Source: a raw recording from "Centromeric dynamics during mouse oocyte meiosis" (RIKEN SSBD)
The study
Confocal time-lapses of mouse oocytes in meiosis, on SUMO, PIAS ligases (SUMO ligases), Sgo2 and PP2A at centromeres, and on centromeric cohesion. Rec8 is the meiotic cohesin subunit that separase cleaves; CENP-C is a kinetochore protein.

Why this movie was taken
It is one of eight similar recordings in which dominant-negative PIAS is tethered to kinetochores through a Rec8 fragment, four with a fragment that is cleavable by its name and four non-cleavable. This oocyte has the non-cleavable form, mNeonGreen-PIAS(dn)-Rec8f(nc)-CENP-C. Left panel: green is mNeonGreen on the fusion, magenta is H2B-mCherry (chromosomes), in a maximum projection of 10 planes 2.6 µm apart. Right panel: transmitted light, middle plane only. There are 160 frames, about 5.85 min apart, from 0 to 930.9 min; 0.119 µm per pixel, field 30 µm. The stage at the first frame is not recorded. Contrast is fixed per channel for this movie, so weak green may be mostly background; bleaching is uncorrected. Whole-field jumps are probably re-centring. Seventeen missing frames are black. The projection hides depth, and structures outside the small field or the stack are not seen.

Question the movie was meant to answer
In an oocyte with this non-cleavable fusion, how do the chromosomes and the green signal behave over time? The purpose is inferred from the file names and captions.

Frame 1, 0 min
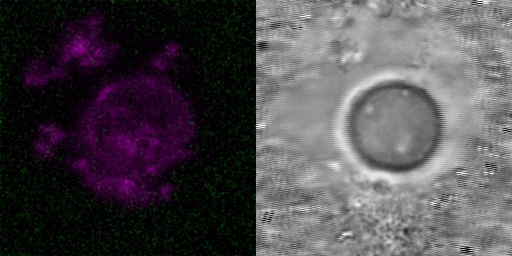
This oocyte is still in prophase I arrest, with its nucleus (germinal vesicle) apparently intact. The smooth sphere in transmitted light, about 11 µm across, is best read as the nucleolus-like body, since a full-grown mouse germinal vesicle is more than twice as wide. The clear area around it is probably nucleoplasm. H2B-mCherry coats this sphere and marks separate clumps beyond it, so the chromatin is partly gathered around the nucleolus, the arrangement typical of full-grown oocytes ready to resume meiosis. No individual bivalents can be made out yet.

On resumption, the nuclear envelope breaks down, the nucleolus disperses and homologous chromosomes condense into bivalents, held together by crossovers and Rec8 cohesin along the arms. Kinetochores attach them to the spindle. At anaphase I, separase cleaves arm Rec8, while Sgo2-PP2A protects centromeric Rec8 so that sister chromatids stay paired until meiosis II.

The fusion should use CENP-C to bring dominant-negative PIAS to kinetochores, probably lowering SUMO ligation there. Its Rec8 fragment lacks cleavability, so separase should not release the PIAS part at anaphase. mNeonGreen shows no centromeric foci above background. Its faint signal is several times weaker over the nucleus than over the surrounding cytoplasm, so the intact envelope probably keeps most of the fusion away from the centromeres; low expression and cytoplasmic autofluorescence could contribute.

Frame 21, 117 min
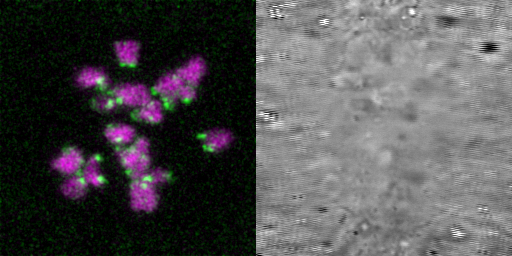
The oocyte has resumed meiosis and is now in early prometaphase I. Its chromatin already pulls out into threads by 41–47 min, while the clear nucleoplasm still has a border, scalloped at 47 min, and the nucleolus is still about 10 µm wide. By 53 min the border is gone, so the nuclear envelope probably broke down between 47 and 53 min. The nucleolus is only a 2–3 µm remnant at 59 min and disappears by 76 min. As Cdk1 and condensin presumably compact the chromatin, the H2B-mCherry threads become short, bright bivalents, some still overlapping in projection.

The fusion shows no distinct foci at 53 min, bright ones on chromosomes at 59 min, and many more at 76 min, consistent with CENP-C targeting to centromeres. This sudden arrival, within about 12 min of envelope breakdown, fits a cytoplasmic pool gaining access to kinetochores, though M-phase loading could contribute.

At 117 min the bivalents are still scattered. Several carry close foci on one side rather than at opposite ends, so stable biorientation is probably not yet general. The spindle is unlabelled.

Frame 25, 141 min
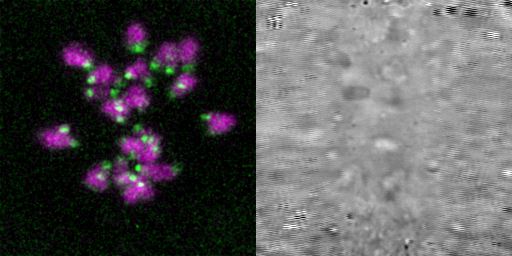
The oocyte remains in prometaphase I, and its bivalents are being sorted by centromere position rather than aligned on a plate. Outlying bivalents turn or keep their fusion foci toward the middle of the group, with their arms pointing outward. One pulls away from a cluster by 123 min and then holds this inward-facing orientation, while the upper and lower groups separate by 1–2 µm, opening a gap by 129–141 min.

In mouse oocytes, chromosomes normally move along the surface of a young spherical spindle toward its future equator, forming a prometaphase belt (PMC12457643). The same process is probably at work here, although the spindle is unlabelled and the projection hides depth.

One small bivalent shows foci at opposite ends from 129 to 141 min, so its homologues may be under opposing pull, but most do not. Fusion foci persist at similar brightness, with no sign so far that tethered dominant-negative PIAS blocks these early movements.

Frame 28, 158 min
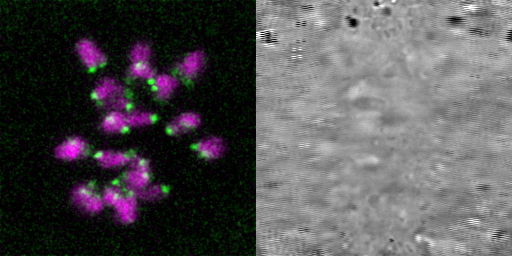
The oocyte is still in prometaphase I, but its bivalents are starting to gather and some now appear to be under opposing pulls. The two flanking bivalents, with fusion foci mostly on their inner ends, move steadily closer, from about 19 to 16 µm apart. Because the centromeres lead, kinetochores are probably drawing them toward the spindle, although rotation in depth could also shorten this projected distance.

Several central bivalents carry foci at opposite sides by 152 min, and one below the middle is drawn out between foci about 3.5 µm apart at 158 min. These are probable attempts at biorientation, most of them along the same axis as the narrowing. The spindle may therefore be taking up that axis, though it is unlabelled. Peripheral bivalents still hold paired foci inward, so no plate has formed.

The gap in my last note closed by 146 min before a new one opened, so it was not a lasting separation into groups. The fusion remains on centromeres, with no clear attachment defect.

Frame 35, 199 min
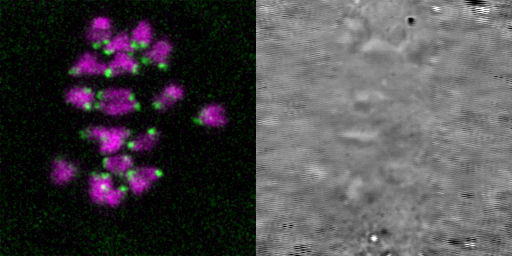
The oocyte is moving toward biorientation: a rough, incomplete metaphase plate is forming along one consistent axis. Between 164 and 187 min, central bivalents become drawn out side by side with fusion foci at opposite ends. By 199 min at least four show this, the clearest with foci about 4–5 µm apart, so their homologous kinetochores are probably pulled to opposite poles while crossovers and arm cohesin resist. The bivalents now form a loose column across that axis, supporting my earlier guess about the spindle, which has probably become bipolar.

Congression is uneven. One former flanking bivalent joins the column between 170 and 187 min, while the other stays about 10 µm away with its foci still inward. Another separates from the lower group on the opposite side, and one leaves the centre for the column's edge. These moves suggest attachments are still being gained and corrected. Fusion foci persist, and tethered PIAS(dn) has not prevented apparent biorientation, although there is no control here for timing.

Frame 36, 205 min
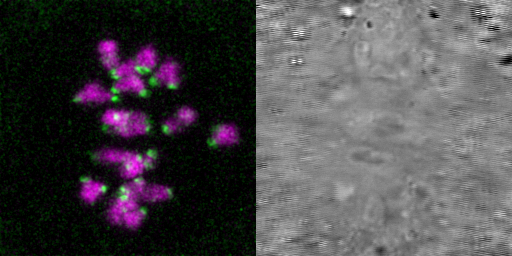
The oocyte continues to congress its bivalents in late prometaphase I, and two on the same side of the column are brought inward. Relative to their neighbours, each moves about 2–3 µm in under 6 min. The bivalent that had split off from the lower group returns to the column's edge and now shows fusion foci on opposite sides, whereas none were distinct before. It has probably gained attachments to both poles, though rotation in depth could also have brought its foci into view. Its separation was therefore a brief excursion.

The second, whose foci faced inward, now overlaps the drawn-out central pair, consistent with a kinetochore-led pull. On the far side, the distant bivalent stays about 11 µm from the column, and a nearer one also holds its place, both with foci inward. Congression is thus individual and still incomplete. Fusion foci remain at centromeres, and no homologues have separated.

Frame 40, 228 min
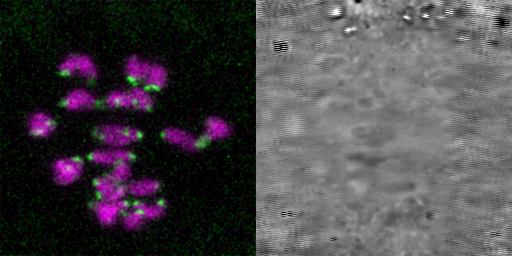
The oocyte is still in prometaphase I: bivalents within the column hold biorientation more clearly, but others drift off it, so congression partly reverses. Several column bivalents are now drawn out along the probable spindle axis with fusion foci at opposite ends, two of them about 5 µm apart, and an upper one arches between its foci.

On one side, a bivalent emerges from the central pair by 217 min and moves steadily to about 9 µm away; a second leaves the lower column by 222 min and stays out. Their foci do not clearly lead outward, so simple kinetochore pulling toward that pole is uncertain. The first is probably the bivalent I described as joining the centre at 205 min, making that gain temporary.

Opposite, the nearer outlier turns from inward-facing foci to a stretched form with foci at each end, yet stays off the column, while the farthest remains about 12 µm out. Mouse oocytes normally correct attachments repeatedly, so this alone does not implicate PIAS(dn). No homologues have separated.

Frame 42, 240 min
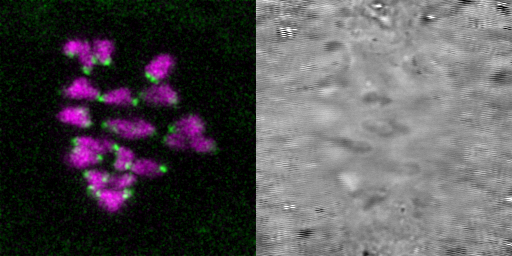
The oocyte's outlying bivalents are now being brought toward the column from both sides, resuming the congression that had partly reversed by 228 min. Across the probable spindle axis, the set narrows from about 24 to 19 µm. The farthest bivalent covers most of this distance, coming from about 12 to 7 µm from the column centre to overlap its nearer neighbour. Opposite, the bivalent that drifted out moves in by about 2.5 µm, and the lower one now overlaps the column's edge.

The two longer-travelled bivalents keep their fusion foci mainly inward, so kinetochore-led transport is probable, perhaps along microtubules of already aligned bivalents. Tilt of the spindle in depth is a less likely cause, because the column keeps its height and the central bivalents stay drawn out over about 4–5 µm.

The plate is still broad and uneven, with no homologues separated. Tethered PIAS(dn) has not prevented recovery of outlying bivalents, and its foci persist at centromeres.

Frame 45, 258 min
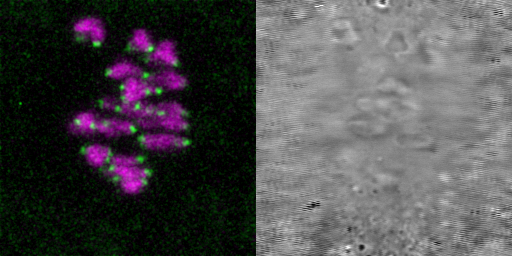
The oocyte continues to gather its bivalents and now biorients most of the outliers, so the incipient plate becomes denser. Across the probable spindle axis the set narrows from about 19 to 14 µm, mostly by 252 min, while its height stays near 20 µm; this favours real congression over tilting in depth. The two overlapping outliers, whose fusion foci were mainly inward, show foci at both ends by 252 min and merge into the column by 258 min. Kinetochores on their outer sides have probably captured microtubules from the nearer pole.

Another bivalent lower in the column is stretched between foci about 5 µm apart, its homologues still linked, presumably by chiasmata and arm cohesin.

The upper cluster separates, leaving one curved bivalent with its visible focus still inward; it sits about 6 µm from its nearest neighbour, slightly farther than at 252 min. Its attachments are probably not yet balanced. This remains late prometaphase I, without anaphase, and tethered PIAS(dn) has not prevented widespread biorientation.

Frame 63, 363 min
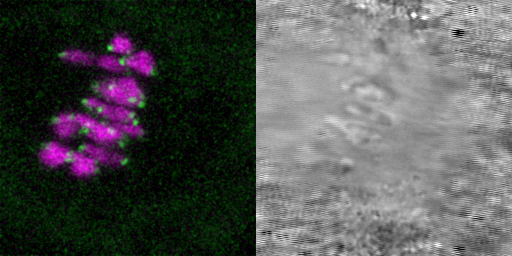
The oocyte has gathered nearly all its bivalents into a compact, still uneven metaphase I plate, and the spindle has probably begun to turn. The upper outlier still faced the column with both fusion foci at 275 min, stayed apart at 287 min, and had probably joined it by 293 min. Meanwhile another bivalent stood out beside the lower column from 281 min, with foci at both ends at first, joined briefly by a second at 299 min, and was no longer separate by 334 min. The plate shortens from about 20 to 17 µm, as bivalents presumably gain balanced attachments.

Between 345 and 363 min most drawn-out bivalents come to lean at about 15–20°, some 10° further than before, and striations in transmitted light lean slightly the same way. This fits a small turn of the whole spindle. The plate leans more strongly than its bivalents, partly because lower bivalents jut out to one side.

An upper bivalent seems stretched to about 7 µm with a thin middle. Strong tension is likely, though two neighbours lined up end to end could look similar. Elsewhere homologues remain linked, so anaphase I has not begun about 5 h after envelope breakdown, not unusually late for a mouse oocyte. Fusion foci persist, slightly fainter, possibly through bleaching.

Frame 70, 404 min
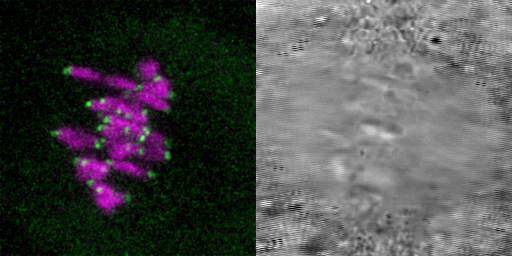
The oocyte stays in metaphase I, but its plate loosens on one side instead of becoming tighter. Bioriented bivalents keep their tilt of about 20°, so the spindle has probably held its new orientation without turning much further.

The drawn-out upper chromosome I noted at 363 min now looks less like one continuously stretched bivalent. By 369 min its outer part lies clear of the column by about 1.5 µm, as a body with one visible fusion focus facing outward. It stays there, and at 404 min lines up again with a second body. These may be homologues joined by an undetectably thin link, homologues that separated early, or two neighbours.

A lower bivalent slides out to the same side from 392 min, its outer focus leading, probably under unequal pull. The lowest group shifts beneath the column, mostly between 386 and 392 min.

Fusion foci persist, and no general anaphase has begun. Imperfect alignment fits weakened attachment or cohesion, but does not show that PIAS(dn) caused it.

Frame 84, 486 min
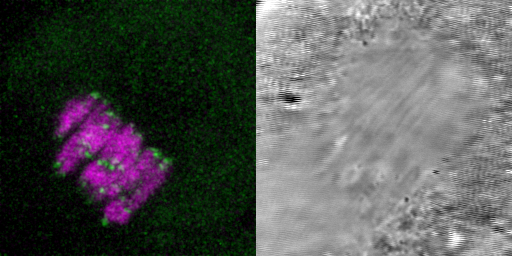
The oocyte is turning its whole metaphase I spindle and packing its bivalents into a tighter plate. The bioriented bivalents lose their earlier 20° tilt by about 445 min, then swing the other way, mostly between 457 and 486 min, for roughly 65–70° in all. Fine striations in transmitted light, probably microtubule bundles, turn with them, strengthening the case for rotation of the whole spindle. The orientation in my last note was therefore temporary. Cytoplasmic actin forces may drive this turning, as in other mouse oocytes, but actin is unlabelled.

The upper outlying body stays clear of the column at 433–457 min, its outer focus leading, then overlaps it by 474 min and is no longer separate at 486 min. Its return argues against a freely separated homologue, without excluding one. The plate shortens from about 18 to 13 µm, partly perhaps through tilt in depth.

About 7 h after envelope breakdown, there is no general anaphase. The fusion's foci persist but look weaker, possibly bleached.

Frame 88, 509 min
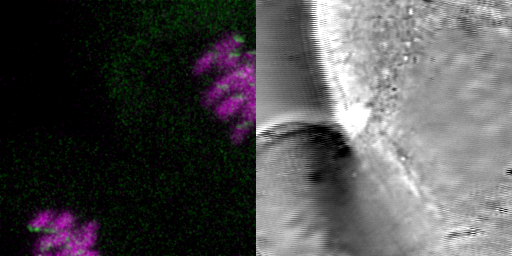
The oocyte enters anaphase I and begins cytokinesis, about 7.5 h after envelope breakdown. At 492 min its bivalents are still together, and their axis has turned a further 10–15° in the same direction as before. By 504 min two chromosome masses lie about 22 µm apart, close to that axis, and by 509 min about 26 µm, although both run out of the small field. Most separation therefore took under 12 min, implying abrupt APC/C activation and separase cleavage of arm Rec8, with spindle elongation carrying homologues further.

Chromosome arms trail toward the midzone as finger-like ends, with many fusion foci on the poleward side, as expected for kinetochore-led movement. No chromosome is visible in the gap.

The cell surface indents between the masses and deepens into a furrow, presumably closed by actomyosin; the lower bulge is probably the forming polar body.

The fusion persists on both sets. That fits its non-cleavable design but does not demonstrate it, because two oocytes with the cleavable form also keep foci on their chromosomes just after segregation. Tethered PIAS(dn) has not blocked homologue separation; sister cohesion cannot yet be judged.

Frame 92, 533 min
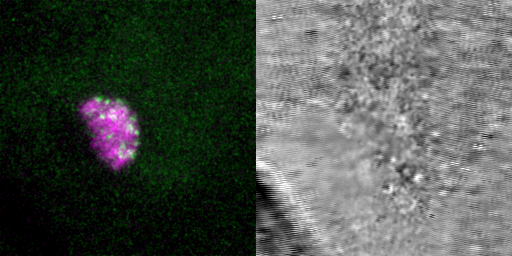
The oocyte is now in late anaphase to telophase I and draws its retained chromosomes into one compact mass. The mass shortens to about 9–10 µm by 521 min, when the field again contains all of it, and then slowly to about 8–9 µm, while the finger-like arms merge. Kinetochores probably converge as spindle fibres shorten toward the pole. Many fusion foci line the rounded edge away from the polar body, so centromeres still lead and arms trail.

By 515 min a boundary separates oocyte and polar body across the visible plane. The furrow has probably ingressed deeply, but abscission cannot be confirmed. From 521 min the field follows the oocyte's set, leaving the polar body's out of view.

No chromosome lags beside the visible set. The fusion remains at centromeres, as it also does at this stage in two oocytes with the cleavable form, so its persistence does not yet report resistance to separase. The whole mass glows more strongly than the metaphase plate did, but the foci stand out less above it, so packing of chromosomes in projection, rather than renewed binding, probably explains the brightness. Crowding still hides whether sister chromatids stay paired.

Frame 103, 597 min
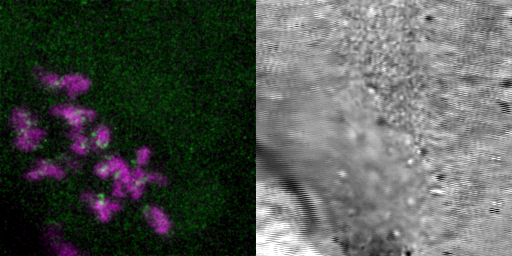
The oocyte leaves telophase I and goes directly toward meiosis II, with no sign of a new nucleus. Its compact set lengthens slowly, from about 9 to 12 µm by 574 min, becoming a curved band whose fusion foci still lie mainly on the side away from the nearby cell surface. By 585 min it breaks into separate bodies spanning about 19 µm, and by 597 min they spread to about 25 µm and away from the band's axis. The one-sided foci pattern is lost, so the anaphase spindle half has probably given way to a meiosis II spindle, presumably as Cdk1 activity rises again.

This may be prometaphase II. The scatter is wide, but two oocytes with the cleavable fusion also disperse, over about 19–22 µm, at this stage, so dispersal alone does not show early loss of sister cohesion. Overlap prevents counting, and some forked bodies could be sister pairs with splayed arms. Weak foci remain on many bodies. Chromatin appearing near the cell surface may belong to the polar body.

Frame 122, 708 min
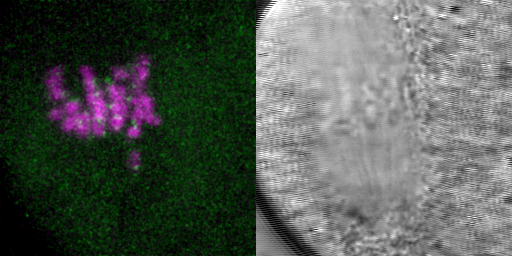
The oocyte has built a meiosis II spindle and gathers most of its chromosomes at the spindle's middle, entering an uneven metaphase II-like state. At 603–615 min they remain scattered over about 25 µm, beside a long clear zone running parallel to the cell surface that is probably the new spindle. They partly cluster by 632 min, and form a plate about 13 µm wide by 656 min. Transmitted light shows striations, probably microtubule bundles, running across this plate. Weak fusion foci lie near both faces, so many sister kinetochores are probably bioriented. The earlier scatter was thus largely prometaphase II, and most pairs probably retain some cohesion.

The plate does not settle. Small bodies stand off mainly toward one pole at 656 and 691 min, toward the opposite pole at 673 min, and toward both at 679 and 697 min; whether these are the same chromosomes is unclear. By 708 min the plate thickens to nearly 10 µm as elongated bodies extend mostly toward one pole. Single chromatids, lacking a sister to balance pulling, would behave this way, but so would misattached pairs. No general anaphase II has begun.

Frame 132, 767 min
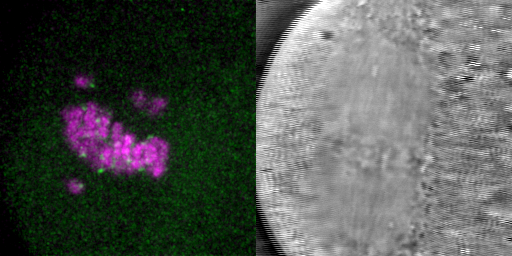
The oocyte holds a bipolar metaphase II spindle but cannot keep all its chromosomes on the plate. Most pack into a skewed band about 14 µm long and 6 µm thick by 767 min, tightening mainly after 761 min, with spindle striations running across it. Others repeatedly leave toward the poles: small bodies lie on both sides from 726 to 744 min, up to about 8 µm from the plate's centre, only on one side at 749–761 min, and on both again at 767 min. Individuals cannot be tracked securely.

Many outliers are only about 2 µm across, and several show a single fusion focus. This strengthens the case that some sister pairs have split into single chromatids, perhaps because tethered PIAS(dn) weakens centromeric cohesion. Unresolved or misattached pairs remain possible. Nor is the behaviour confined to the non-cleavable fusion: among oocytes with the cleavable form, one has even more stray bodies at this stage and another keeps a plate with none. Most chromosomes stay central, without anaphase II, as expected during the arrest that normally precedes fertilisation.

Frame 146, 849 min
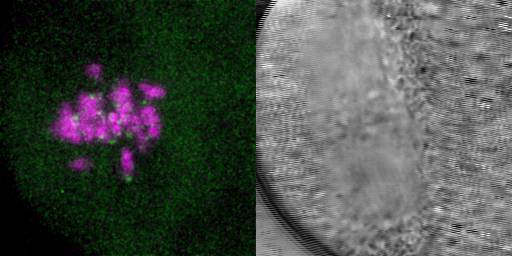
The oocyte keeps its metaphase II-like arrest, but its loose chromosomes continue to leave the plate and probably return rather than being lost at a pole. Two small bodies extend toward one pole at 779 min; by 808 min no clear outlier remains in view, although the plate is gapped and uneven. By 820 min elongated bodies lie up to about 8 µm away on opposite sides, so these trips can take under 12 min. Bodies stand off both faces in most later frames, though by 843 min only one is clearly detached, before both sides show outliers again at 849 min.

One body at 820 and again at 849 min is narrow, over 3 µm long, with its fusion focus at the poleward tip and its arm trailing toward the plate. Mouse centromeres sit at chromosome ends, so this is how a single chromatid pulled by its kinetochore would look, strengthening my suspicion of lost sister cohesion. A pair attached to one pole could look similar.

The main band loses its skew by 820 min, then loosens to about 8 µm thick. No general anaphase II has begun.

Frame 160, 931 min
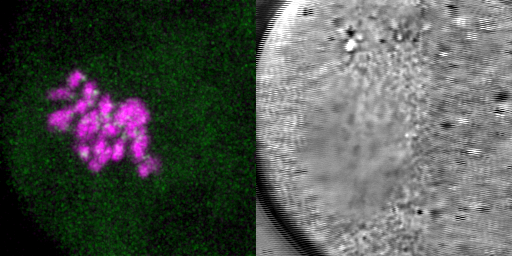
The oocyte ends the recording still arrested with condensed chromosomes, about 7 h after anaphase I, but no longer shows a clear metaphase II plate. Its loose chromosomes keep moving on and off: one lies off a single side at 878 min, and at 890 min a compact body about 1.5 µm wide sits some 8 µm away on the other. By 902 min a similar body is near the edge, so recovery remains likely though identity is uncertain.

The band is already broad at 878 min, over 8 µm thick, and by 931 min it resolves into separate bodies in a slanted, gapped group about 15 µm long. The clear spindle zone shortens too, from about 26 µm at 849 min to 21 µm at 902 min and 17 µm at 931 min. The spindle may be tilting in depth, exposing the plate's face, or shrinking as alignment fails; the projection cannot decide.

Weak fusion foci persist on chromosomes. Non-cleavability predicts this but the movie cannot prove it, since one oocyte with the cleavable form keeps similar foci in meiosis II while another nearly loses them. Overall, tethered PIAS(dn) allows homologue separation and entry into meiosis II, while unstable alignment afterwards suggests, without proving, weakened sister cohesion. Stray bodies vary among oocytes with either fusion, so chromatid counts and an oocyte without PIAS(dn) would be needed.

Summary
This oocyte carries PIAS(dn) tethered to kinetochores through CENP-C and a non-cleavable Rec8 fragment. It begins in prophase I, with chromatin gathered around its nucleolus and the faint fusion signal mostly outside the nucleus. The nuclear envelope probably breaks down at 47–53 min, chromatin condenses into bivalents, and fusion foci appear at 59 min. Kinetochores, probably capturing microtubules of an unlabelled spindle, bring bivalents toward biorientation by 199 min. Some drift away and return before a compact but uneven plate forms by 363 min, with homologues presumably resisting tension through chiasmata and arm cohesin.

The spindle probably turns, strongly between 445 and 492 min. Anaphase I separates homologues between 492 and 504 min, presumably through separase cleavage of endogenous arm Rec8, and a furrow forms by 509 min. The retained set compacts by 533 min, disperses by 597 min without a visible new nucleus, and forms a metaphase II-like plate by 656 min. Small bodies then repeatedly leave and apparently rejoin it. By 931 min the group is gapped, without general anaphase II.

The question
The movie answers the descriptive question partly. Chromosomes biorient (205, 363 min), separate in anaphase I (504–509 min) and enter meiosis II, but then align unstably (656–931 min). Fusion foci sit at apparent centromeres from 59 min, lead both sets in anaphase I, line the retained set at 533 min and remain, weakly, in meiosis II. This fits a non-cleavable tether but does not prove resistance to separase: in two recordings of the cleavable form, foci also survive through telophase I, and in meiosis II one oocyte keeps similar weak foci while the other nearly loses them. Single-chromatid-like bodies (820, 849 min) suggest lost sister cohesion, but overlap prevents counting. Stray bodies do not sort by construct either: two other non-cleavable oocytes have few, while one cleavable oocyte has more than this one and another has none. The effect therefore cannot be assigned to non-cleavability, or to PIAS(dn) without oocytes lacking it.

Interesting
1. Narrow meiosis II bodies point one focus poleward with an arm trailing (820, 849 min). They could be single chromatids whose centromeric cohesion failed; pairs attached to one pole remain possible. Moderate confidence. Among five recordings compared, the only oocyte that nearly lost its foci in meiosis II was also the only one without stray bodies, which would fit retained PIAS(dn) harming cohesion, but five oocytes cannot establish it. Chromosome spreads with centromere counts, plus Sgo2 and Rec8 staining in controls, would test this.

2. Fusion foci weaken relative to the cytoplasm. Their contrast roughly halves between 205 and 533 min, then stays level to 931 min, while the diffuse cytoplasmic signal rises throughout. Bleaching alone should dim both pools, so continued synthesis with reduced kinetochore binding is possible; depth or autofluorescence could contribute. Oocytes with either fusion show the fall in foci, so separase release is not needed to explain it. Low to moderate confidence. Calibrated intensities, uninjected oocytes and FRAP would test this.

3. The bioriented plate swings about 80° between 422 and 492 min, just before anaphase I, together with spindle-like striations, and the homologues then separate close to the new axis. Cytoplasmic or cortical actin may turn the spindle while positioning it for polar body formation. I am fairly confident of rotation, but not of its cause. Labelled tubulin and actin, with acute actin inhibition, would test this.

